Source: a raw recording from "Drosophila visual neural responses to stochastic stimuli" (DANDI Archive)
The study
The authors change ion channel expression in single cell types of the fruit fly motion-detection circuit, to ask how the timing of excitatory and inhibitory inputs to the direction-selective T4 and T5 cells sets their speed tuning.

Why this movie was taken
It is one of many recordings of Mi1, an excitatory medulla input to T4, made in control and manipulated flies during visual stimulation. This living female carries a dominant-negative eag potassium channel in Mi1. Two-photon imaging (930 nm) of the optic lobe; Mi1 expresses GCaMP6f (shown in grey, brighter when calcium rises). One panel. The clip is an excerpt (raw frames 5689-6468 of 10105) with 4 raw frames averaged per movie frame, about 0.31 s each, 0 to 59.69 s, assuming 13 Hz (the series header says 3 Hz, thought an error). Averaging hides faster changes. Contrast is fixed within the clip, gamma 0.9, slight smoothing; no bleaching correction. Stored frames appear already motion-corrected, so black margins or jumps can occur. Stripes or uniform flicker are probably stray stimulus light. Scale, orientation and the stimulus at each moment are not recorded. The clip was not chosen for its content and may be uneventful.

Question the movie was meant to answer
Does calcium fluorescence in the Mi1 neurons change during the session, and if so where, when and how fast?

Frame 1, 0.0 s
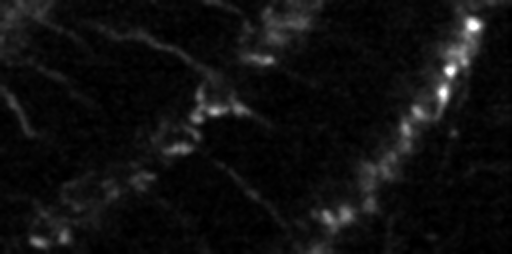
Mi1 neurons carry the ON signal through the medulla, with roughly one cell per visual column. In earlier work, the lamina cell L1 hyperpolarises when light rises, and driving L1 lowers calcium in Mi1 (PMC6079023). When light rises, L1 therefore releases less glutamate and Mi1 depolarises, calcium enters through voltage-gated channels, and Mi1 releases acetylcholine onto T4 dendrites in layer M10. The sign inversion is shared among several inhibitory synapses, including GABAergic ones (PMC6845231), so "release from L1 inhibition" below is shorthand. Mi1 signals mainly with graded voltage, so its potassium conductances help set how fast it responds and recovers. Dominant-negative eag should weaken one of these currents, perhaps prolonging depolarisation and delaying the excitation T4 compares with its other inputs. GCaMP6f reports the resulting calcium, though its own kinetics and the averaging smooth the time course.

Here the neurites run across the layers as thin, dim processes, linking arbors in two roughly parallel bands. The more beaded, brighter band is probably the M9/10 output layer, where varicosities line up column by column; the sparser, branched band is probably M5, and hazy arbors beyond it may belong to M1. Varicosities outshine the connecting neurites and differ among themselves, but one frame cannot separate higher calcium from greater volume, indicator level or better focus. I therefore take this as a reference state, not proof of rest or of a response.

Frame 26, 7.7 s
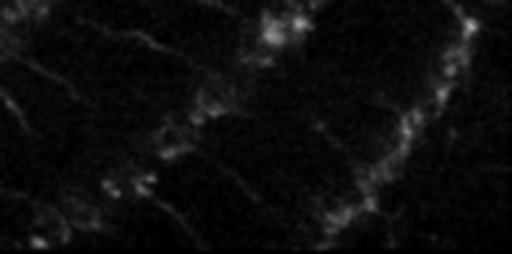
The Mi1 neurons go through a shared calcium rise and then fall to a low state. Within 0.3-0.6 s of the start, M5 arbors and the terminals at both ends of the presumed M9/10 band brighten; most dip together near 1.2 s and recover, so columns begin in step. They separate later: terminals at one end are strongest in the first 0.6 s, whereas one M5 arbor and its incoming neurite peak near 3.7 s without changing shape, together with varicosities at the opposite end of the band. The space between cells stays almost black, so stray light alone is a poor explanation. Light-driven release from L1 inhibition would produce this, with depolarisation spreading along the neurite toward the T4 contacts, but the stimulus is unknown.

The fall has two parts. Between 4.3 and 4.6 s that arbor, its neurite and those varicosities lose a third or more of their signal while the hazy arbor at the end of the M5 row is unchanged, so calcium is probably falling. Between about 5 and 7 s the hazy arbor brightens by more than half and other neurites come into view, so a depth shift probably deepens the later loss, and by 7.7 s the active arbor is below its starting level. I cannot attribute a slow recovery to reduced eag current.

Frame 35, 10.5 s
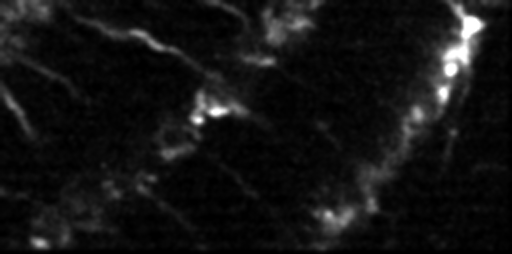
A second calcium rise begins abruptly in a subset of Mi1 neurons, after nearly two seconds with little change. Between 9.5 and 9.8 s the varicosities at one end of the presumed M9/10 band brighten, and by 10.5 s several reach the top of the display range, so their peak is unknown. One M5 arbor and its incoming neurite rise over the same interval. These varicosities keep their positions and outlines while the middle of the band stays dim, which favours calcium entry over a depth shift or stray light. A neighbouring M5 arbor does change shape, though, so some focus drift may contribute.

The neurite entering the bright end of the band brightens too, so those terminals probably belong to different columns from the active M5 arbor. Brightening locally within one patch of visual space would relieve L1 inhibition in just these columns and increase acetylcholine release onto T4, but the stimulus is unknown. No decay is visible yet, so the effect of reduced eag current on recovery cannot be judged.

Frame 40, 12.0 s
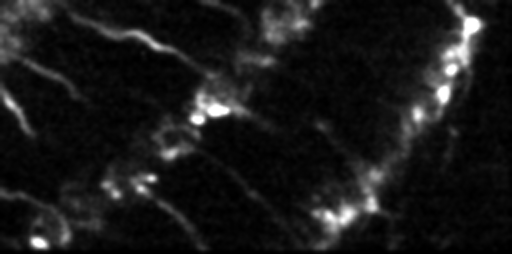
Calcium now rises in a further set of Mi1 columns while the earlier response stays high. At the end of the presumed M9/10 band that lit up first, several varicosities dim by a fifth to nearly a third within about 0.3-0.6 s of 10.5 s but partly recover by 12.0 s, and two varicosities further along brighten, one of them to the display limit. The endmost terminal also stays near that limit, so the response spreads along the band rather than ending. From about 11.4 s the varicosities at the opposite end brighten, and two M5 arbors, dim until then, rise sharply by 11.7 s together with the neurite leaving them. That joint rise in fixed positions suggests depolarisation along whole cells. By 12.0 s other incoming neurites are brighter too, so the increase is widespread but staggered.

Mi1 cells relieved of L1 inhibition at different moments would behave this way, but the order alone cannot establish a moving stimulus. Some faint processes also become sharper, so a small focus change may contribute. The early dip shows that signal can fall quickly here despite dominant-negative eag; because it is brief and partial, and without the stimulus or a control, it does not measure eag's effect.

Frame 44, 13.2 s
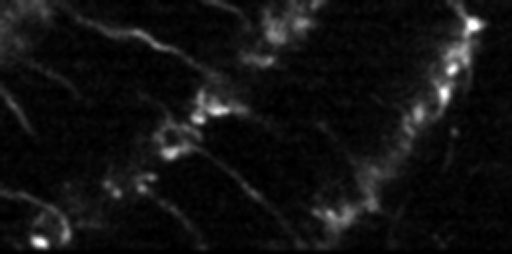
The widespread calcium rise is now subsiding in most Mi1 columns, unevenly. The two small M5 arbors that rose at 11.7 s, and the neurite leaving them, fade together by 13.2 s. Varicosities at that end of the presumed M9/10 band also fall, mostly after 12.6 s, following a brief dip and rebound that I treat as flicker. Renewed L1 inhibition would close calcium channels while pumps clear calcium, probably reducing acetylcholine release onto T4.

One Mi1 cell goes the other way: its ring-shaped M5 arbor holds or gains signal, and its output-bound neurite brightens steadily from 12.6 s. A later depolarisation in that column could explain this, but a fine process entering the arbor also appears and the band's texture changes, so a small depth shift is at least as likely. That shift may contribute to the fading elsewhere, so the roughly one-second decline is not a clean measure of recovery with dominant-negative eag.

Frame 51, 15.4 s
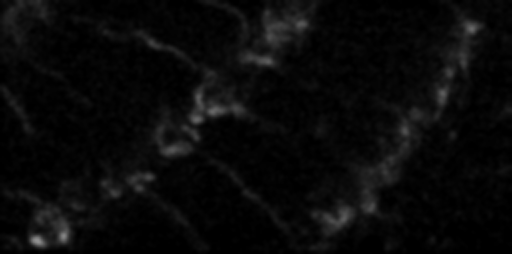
The Mi1 neurons make one more shared calcium rise before leaving their high-calcium state abruptly. After a decline to about 13.8 s, the most active M5 arbor, the two small M5 arbors and the far M5 arbor brighten again by 14.5 s, as do terminals at both ends of the presumed M9/10 band; the ring-shaped arbor and its output-bound neurite gain a little. The small arbors rise by about half, in fixed positions, so renewed depolarisation in many columns is the likely cause, probably through another release from L1 inhibition.

Between 14.8 and 15.4 s nearly all of this is lost. The endmost terminal, long near the display limit, falls by more than half, and incoming neurites and M5 arbors, including the ring-shaped one, fade in the same step. Returning L1 inhibition across many columns could repolarise the cells and cut calcium entry, with less acetylcholine reaching T4. The high state has then lasted about five and a half seconds since the rise at 9.8 s.

A depth shift is a strong alternative for part of the drop: the hazy arbor at the end of the M5 row, which had not followed the responses, dims by about a third in the same step, and arbor outlines change. The drop therefore probably mixes falling calcium with lost focus, and cannot time recovery with reduced eag current.

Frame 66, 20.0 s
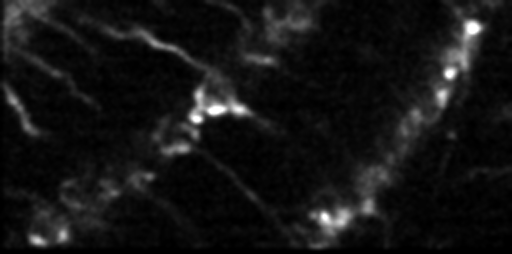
Mi1 cells stay mostly in a low-calcium state until 19.4 s, then most columns fire up together within about 0.6 s. One M5 arbor rises most, its varicosities reaching the display limit, and its incoming neurite brightens with it. The ring-shaped arbor and the far M5 arbor roughly triple, and other incoming neurites and terminals at both ends of the presumed M9/10 band also rise. The middle of the band and the hazy arbor at the end of the M5 row barely change, and the space between cells stays dark, so calcium entry explains this better than stray light. Release from L1 inhibition is the probable drive, and would raise acetylcholine release onto T4. The rise comes about ten seconds after the abrupt one at 9.8 s, so a repeating stimulus may be setting the rhythm.

Weaker rises near 16.6-16.9 and 18.5 s, each gone within about half a second, reach the same M5 arbor, its neurite and the endmost terminals; these may be small responses or brief focus changes. Columns still differ in size: the two small M5 arbors gain far less than their neighbours. Slight changes in arbor outline leave room for some depth shift, and recovery from the new rise is not yet visible.

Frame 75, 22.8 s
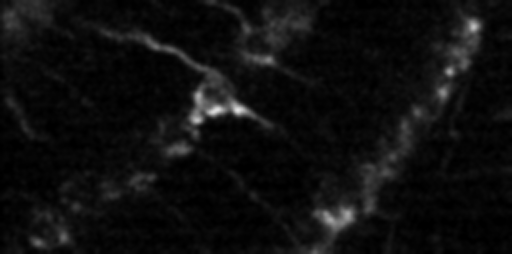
The Mi1 neurons are now coming down from the calcium rise of 19-20 s, and columns recover at different times. The response holds until 20.3 s; by 20.9 s several incoming neurites have faded and the terminals at the first-activated end of the presumed M9/10 band have started to dim. These terminals keep their positions and lose signal over about two seconds, as expected if renewed L1 inhibition repolarises the cells, calcium channels close and pumps clear calcium. Acetylcholine release onto T4 would then probably fall.

The most active M5 arbor holds longer, together with the terminal cluster at the opposite end of the band. Its output-bound neurite can now be followed into that cluster and brightens with it until 21.8 s, so arbor, neurite and terminals probably belong to one Mi1 cell, seen from input to output. The cluster then drops within one movie frame while the arbor fades more gradually. The incoming neurite does not brighten with the output side, and fine processes elsewhere come into view, so a depth shift probably contributes. The slow decline is compatible with weakened eag current, but indicator kinetics, focus and the unknown stimulus could equally account for it.

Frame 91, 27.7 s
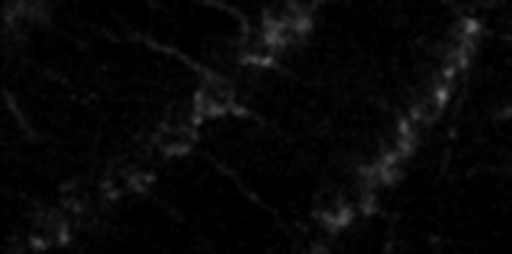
The Mi1 neurons make two brief shared calcium rises before passing into a low-calcium state. After fading slightly to 24.3 s, several M5 arbors, the terminals at both ends of the presumed M9/10 band and some incoming neurites brighten within one movie frame, by 24.6 s. The opposite terminal cluster rises with the most active M5 arbor that feeds it. By 25.8 s the small M5 arbors, that cluster and the incoming neurites have dimmed. A second rise, strongest in the endmost terminals and one incoming neurite and weaker in the active arbor, peaks near 26.5 s. Depolarisation in somewhat different sets of columns would explain this, through successive releases from L1 inhibition.

Between 26.8 and 27.7 s the active arbor, its incoming neurite and the endmost terminal lose more than half of their signal, while most outlines remain recognisable. Renewed L1 inhibition could do this by closing calcium channels, with less acetylcholine then reaching T4. The middle of the output band falls only slightly, and the hazy arbor at the end of the M5 row by about a third. The larger loss in the responsive cells favours falling calcium, but a depth shift may contribute, so this sub-second fall does not cleanly measure recovery with reduced eag current.

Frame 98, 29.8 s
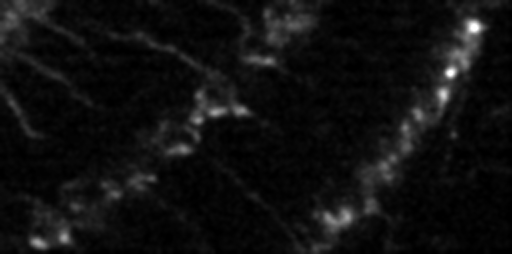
The Mi1 neurons climb out of the low-calcium state in two steps: a modest rise shared by several columns, then an abrupt one concentrated at one end of the presumed M9/10 band. From 28.0 to 29.2 s several M5 arbors and incoming neurites regain signal, consistent with weak depolarisation. After a brief dip, the endmost terminal and another varicosity nearby reach the display limit between 29.5 and 29.8 s, in fixed positions. The middle of the band changes little and the space between cells stays mostly dark, so local calcium entry is the likely cause. Release from L1 inhibition in those columns would explain it and raise acetylcholine release onto T4.

This is the third abrupt rise at intervals of about ten seconds, after those at 9.8 and 19.7 s, so a repeating stimulus probably paces the cells. Incoming neurites brighten in the same step, but the output-bound neurite and the hazy arbor at the end of the M5 row do not, so columns differ or focus shifted slightly. The onset takes one movie frame or less; with no decay yet, eag's role in recovery remains untested.

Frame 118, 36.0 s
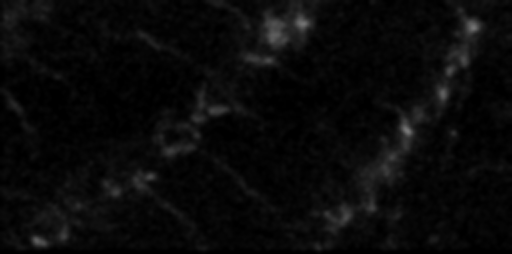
One Mi1 cell goes through a strong whole-cell calcium rise, then returns to a low state. Its incoming neurite, M5 arbor and output-bound neurite brighten together from 29.8 s in fixed positions and peak near 32.3 s, with some arbor varicosities at the display limit. The terminal cluster that this neurite enters, opposite the endmost terminal, peaks with them. This favours depolarisation spreading from input to output along the cell, probably through release from L1 inhibition, and matches the sizes reached near 12 and 20.5 s. The adjacent ring-shaped arbor stays dimmer but nearly doubles and peaks at the same time, so the two columns share much of their drive. The endmost terminals, which fired at 29.8 s, have already passed their peak, so columns differ in timing.

The arbor does not decay smoothly. After a step down it stays fairly bright until 34.2 s and then loses two thirds of its signal by 35.7 s; the cluster and output-bound neurite dim earlier, from about 32.6 s. Renewed L1 inhibition and calcium clearance would explain this, and a plateau before a fall of about 1.5 s suggests continuing drive more than slow clearance. However, the hazy arbor at the end of the M5 row sharpens into bright spots and a curved process appears mid-band, so a depth shift probably contributes to the late loss.

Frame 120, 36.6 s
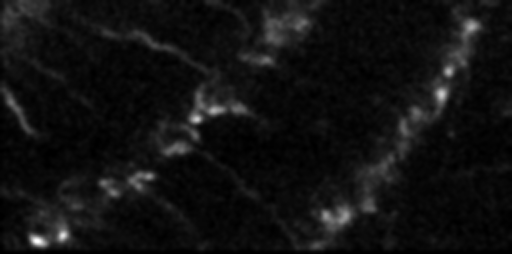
The Mi1 neurons leave their low state in a fast rise across many columns, probably calcium entry combined with a return of focus. Signal changes little until 36.3 s. Within one movie frame, two incoming neurites and several M5 arbors then brighten, and two varicosities of the arbor at the far end of M5 approach or reach the display limit. Terminals at both ends of the presumed M9/10 band gain signal too, while the space between cells stays dark. Release from L1 inhibition across these columns would depolarise the cells this way and raise acetylcholine release onto T4.

The mid-band does not join in: its curved process and brightest spot fade by 36.3 s, before the main rise. The hazy arbor beside M5 loses its sharp spots, and one incoming neurite becomes visible along more of its length. Depth is therefore shifting again, which strengthens the suspicion that defocus contributed to the preceding fall. Onset is too fast to resolve here, and recovery with reduced eag current is not yet visible.

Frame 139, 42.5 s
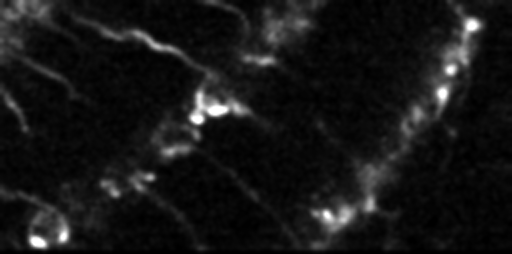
The Mi1 neurons go through two more calcium rises, separated by a short low state, and the second leads into a stronger one. The 36.6 s response is brief: by 37.2 s most M5 arbors, incoming neurites and output terminals have dimmed. Their outlines are kept, and the mid-band and the hazy arbor at the end of the M5 row lose less, so falling calcium, probably from renewed L1 inhibition, explains this better than defocus. A fall within about 0.6 s also shows that slower declines are not a fixed limit set by dominant-negative eag.

Between 38.5 and 39.4 s many columns rise together, about nine seconds after the last abrupt rise. The most active M5 arbor and the terminal cluster it feeds then dip together near 40.0 and 41.5 s and recover together each time, as expected of one cell, and the arbor exceeds its earlier level by 42.5 s. The endmost terminal stays bright from 39.4 s, perhaps sustaining acetylcholine release onto T4. From 41.5 to 42.5 s the far M5 arbor more than doubles with its incoming neurite, so calcium is probably rising along another cell, although its ring also looks fuller and a small depth shift may add to it. The ring-shaped arbor gains less, so light drive probably differs between columns.

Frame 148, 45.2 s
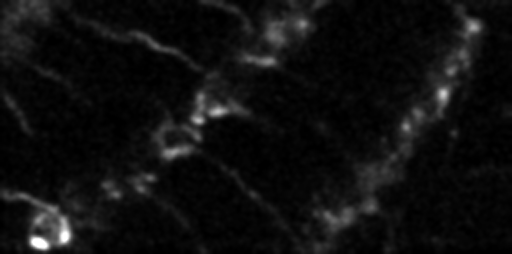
The most active Mi1 cell holds its calcium high for nearly two seconds, then falls quickly while a distant column reaches its strongest response. The active cell's M5 varicosities remain at the display limit until 44.3 s; by 44.9 s they and the incoming neurite have dimmed together, and they fade further by 45.2 s with the arbor's outline kept. Renewed L1 inhibition, ending calcium entry along the whole cell, would explain this. Its terminal cluster starts lower: it drops by about a quarter in the first half second, holds, and falls again from 44.6 s. The endmost terminal does much the same, stepping down after 42.5 s and again by 44.9 s, so acetylcholine release onto T4 probably falls there too.

Meanwhile the far M5 arbor and its incoming neurite climb to their brightest of the movie so far near 44 s, the arbor staying close to the display limit, and the adjacent ring-shaped arbor keeps its signal. A joint rise in arbor and neurite suggests continued depolarisation of that cell, so light drive may differ by column. However, the ring looks more complete and the hazy arbor at the end of the M5 row resolves into spots, so a depth shift probably contributes. The sustained plateau could reflect continuing light as easily as reduced eag current.

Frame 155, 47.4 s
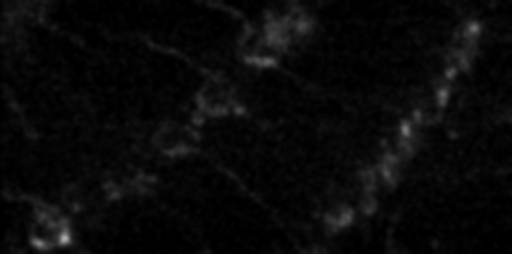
The Mi1 neurons that had stayed bright now recover too, so the M5 layer falls into a low-calcium state, one column after another. The far M5 arbor keeps its varicosities near the display limit until 46.2 s, although its incoming neurite is already fading; both are much dimmer by 47.1-47.4 s. The ring-shaped arbor and its neighbour dip and rebound to 46.2 s, together with an output-bound neurite, then lose most of their signal over about a second. Renewed L1 inhibition, repolarising these cells and ending calcium entry, would explain a decline shared by arbors and neurites.

The output band does not follow fully: the endmost terminal dims, but mid-band varicosities hold, so acetylcholine release onto T4 need not fall everywhere. Different light drive could cause this, but the far arbor's texture changes, while another M5 arbor shows more of its ring and a fine output-bound process. A depth shift therefore probably exaggerates the M5 loss, and the decline cannot measure recovery with reduced eag current.

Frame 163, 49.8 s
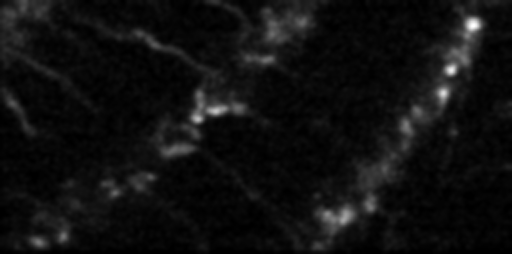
The Mi1 neurons leave their low state through two calcium rises, the second concentrated in the output terminals. Between 48.0 and 48.3 s the most active M5 arbor roughly doubles with its incoming neurite and the terminal cluster it feeds, and the endmost terminals rise almost as much. Arbor and neurite dim together from 48.9 to 49.5 s, probably as L1 inhibition partly returns.

Within one movie frame, by 49.8 s, the endmost terminal and a varicosity nearby reach the display limit, and several incoming neurites brighten again. The same arbor only regains roughly its 48.6 s level, so those terminals probably belong to other, more strongly driven columns, as at 29.8 s. Release from L1 inhibition there would raise acetylcholine release onto T4. Similar rises came at 9.8, 19.7, 29.8 and 38.5-39.4 s, so the cells keep a cycle of about ten seconds, probably paced by the stimulus. The mid-band and the far M5 arbor barely change in this step, which argues against stray light.

The active arbor switches between a fuller ring and a bright bar, so small depth shifts contribute. Recovery from the second rise, where weakened eag current might matter, is not yet visible.

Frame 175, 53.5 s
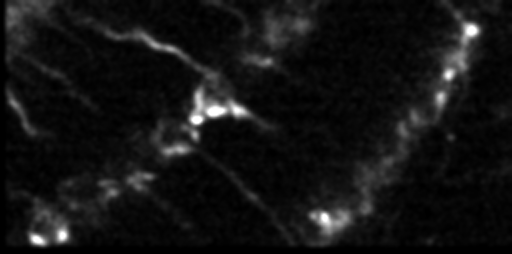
The Mi1 neurons stay in a high-calcium phase with an uneven dip in the middle, then rise again together by 53.5 s. At 50.5 s the most active M5 arbor, several incoming neurites and the terminal cluster that arbor feeds join the response begun at 49.8 s. The endmost terminal holds until 51.1 s and is clearly dimmer by 52.0-52.9 s, as two incoming neurites fade, probably because L1 inhibition returns in those columns. The active arbor only fluctuates, dipping briefly at 52.0 s without nearing its resting level.

Between 52.9 and 53.5 s the active arbor reaches the display limit with its incoming neurite and its terminal cluster, as expected if the whole cell depolarises. The endmost terminal, and the long neurite leaving the ring-shaped arbor for a target beyond that cluster, brighten too, all in fixed positions. The mid-band does not change and the hazy arbor changes little, so renewed calcium entry in selected columns is likelier than stray light, and should raise acetylcholine release onto T4.

The far M5 arbor brightens earlier, by 52.3 s, while others decline, but its ring also becomes fuller, so focus may contribute. Because recovery is partial and differs between columns, this interval does not isolate eag's effect.

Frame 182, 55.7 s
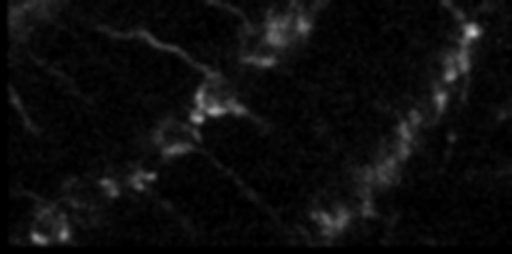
The Mi1 neurons recover from the 53.5 s calcium rise in two stages, with a short shared rise between them. The terminal cluster fed by the most active M5 arbor loses about half of its signal by 54.5 s, ahead of the arbor itself, which stays at the display limit until 53.8 s and then dims with its incoming neurite. The endmost terminal also dims strongly by 54.5 s. Within the next 0.6 s it recovers almost to its earlier peak, while the active arbor, its cluster and the ring-shaped arbor rebound more weakly. All have fallen again by 55.7 s, the active arbor to about half its peak with its outline kept. A brief second release from L1 inhibition, strongest in the endmost columns, would explain the rebound; its return would end calcium entry and lower acetylcholine release onto T4.

The long neurite leaving the ring-shaped arbor fades by 54.8 s as that arbor dims. The far M5 arbor holds until 55.1 s and then drops, so columns again differ. The hazy arbor at the end of the M5 row gains slightly, so a small depth shift may exaggerate the final loss. Because the decline is interrupted by new drive, and without a control, its pace cannot be credited to reduced eag current.

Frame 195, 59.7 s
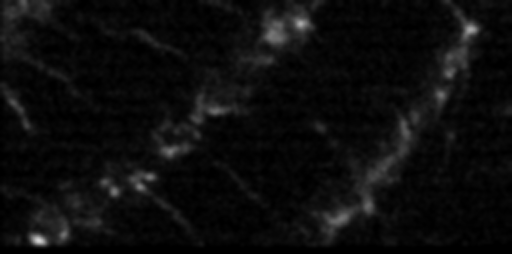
The Mi1 neurons make one brief, local calcium rise, fall to a shared low by 57.8 s and recover only partly. At 56.3 s the endmost terminal and a varicosity just along the presumed M9/10 band brighten in place while the most active M5 arbor gains nothing, so calcium probably enters other columns released from L1 inhibition. By 57.8 s those terminals, several incoming neurites and most M5 arbors have dimmed, the active arbor almost disappearing. Renewed inhibition would explain this and reduce acetylcholine release onto T4.

Depth also shifts: at 57.8 s a curved process sharpens in the mid-band, which holds its signal, and the hazy arbor at the end of the M5 row keeps its bright spots. By 59.7 s the endmost terminal, ring-shaped arbor and far M5 arbor have partly regained signal, but the active arbor and its neurite remain weak, perhaps partly out of focus. Across the minute, high phases of about five to seven seconds thus alternate with low ones on a cycle of about ten seconds, with sub-second rises, column-by-column differences in size and timing, and falls of roughly half a second to two seconds; eag's contribution remains unresolved.

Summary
Mi1 neurons carry the ON signal through the medulla. In earlier work, a light increase relieves inhibition from L1 and its partner circuits (PMC6845231), so Mi1 depolarises, admits calcium and releases acetylcholine onto T4. Here Mi1 calcium alternated between high and low phases about every ten seconds. Abrupt shared rises came at 9.8, 19.7, 29.8, 38.5-39.4 and 49.8 s, the clip opens in a high phase, and low phases began near 5, 15.4, 27, 35, 45 and 56 s. The most active M5 arbor, its incoming and output-bound neurites and the terminal cluster they feed behaved as one cell, peaking near 3.7, 12, 20.5, 32, 42.5 and 53.5 s; neighbours differed in size and timing. The rhythm probably follows the stimulus: a control recording has the same ten-second cycle. Tissue depth also shifted, sometimes exaggerating losses. Weaker eag current could prolong depolarisation, but without the stimulus record and matched fields its effect cannot be separated from changing light drive, indicator kinetics and focus.

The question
Yes, for change and for where and when. The active M5 arbor averaged about 2.6 times brighter in high phases than in low ones, its terminals and the endmost terminals about 1.7-1.9 times, while the mid-band and the hazy arbor at the end of the M5 row hardly differed. Rises at 9.8, 19.7, 29.8 and 49.8 s took about one or two movie frames (0.3-0.6 s) in fixed positions. Falls took roughly half a second to two seconds. Single falls can mix in focus loss, but low phases recur when the hazy arbor is bright (7.7, 57.8 s) and when it is dim (15.4, 27.7, 47.4 s), so defocus does not explain the cycle. Smaller rises occur within both phases, for example at 14.5, 24.6, 36.6 and 55.1 s. Onsets may be faster than averaging allows, and peaks at the display limit have unknown size.

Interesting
1. The cycle lasts about ten seconds, roughly half high and half low. The same period appears in another recording of this fly, in another eag-manipulated fly and in a control, so it does not require reduced eag current. Confidence is high for the recurrence and moderate that a repeating stimulus causes it. Test it by aligning the longer recording to the stimulus log.

2. Within a cycle the endmost terminals usually jump first, while the most active M5 cell reaches its maximum up to about three seconds later. Different patches of the visual field receiving different light could do this; so could different contributions from focus. Confidence is moderate for the order, low for the cause. Test it by mapping each column's receptive field with local flashes, in control and eag-manipulated flies.

3. Tissue depth drifts on a separate, irregular schedule: the hazy arbor brightens near 6.5-13, 34-36, 41-45 and 57-60 s, out of step with the ten-second cycle. Muscle or gut contractions might move the brain. Confidence is moderate for movement, low for its source. Test it with volumetric imaging, a calcium-insensitive reference label and simultaneous behavioural video.

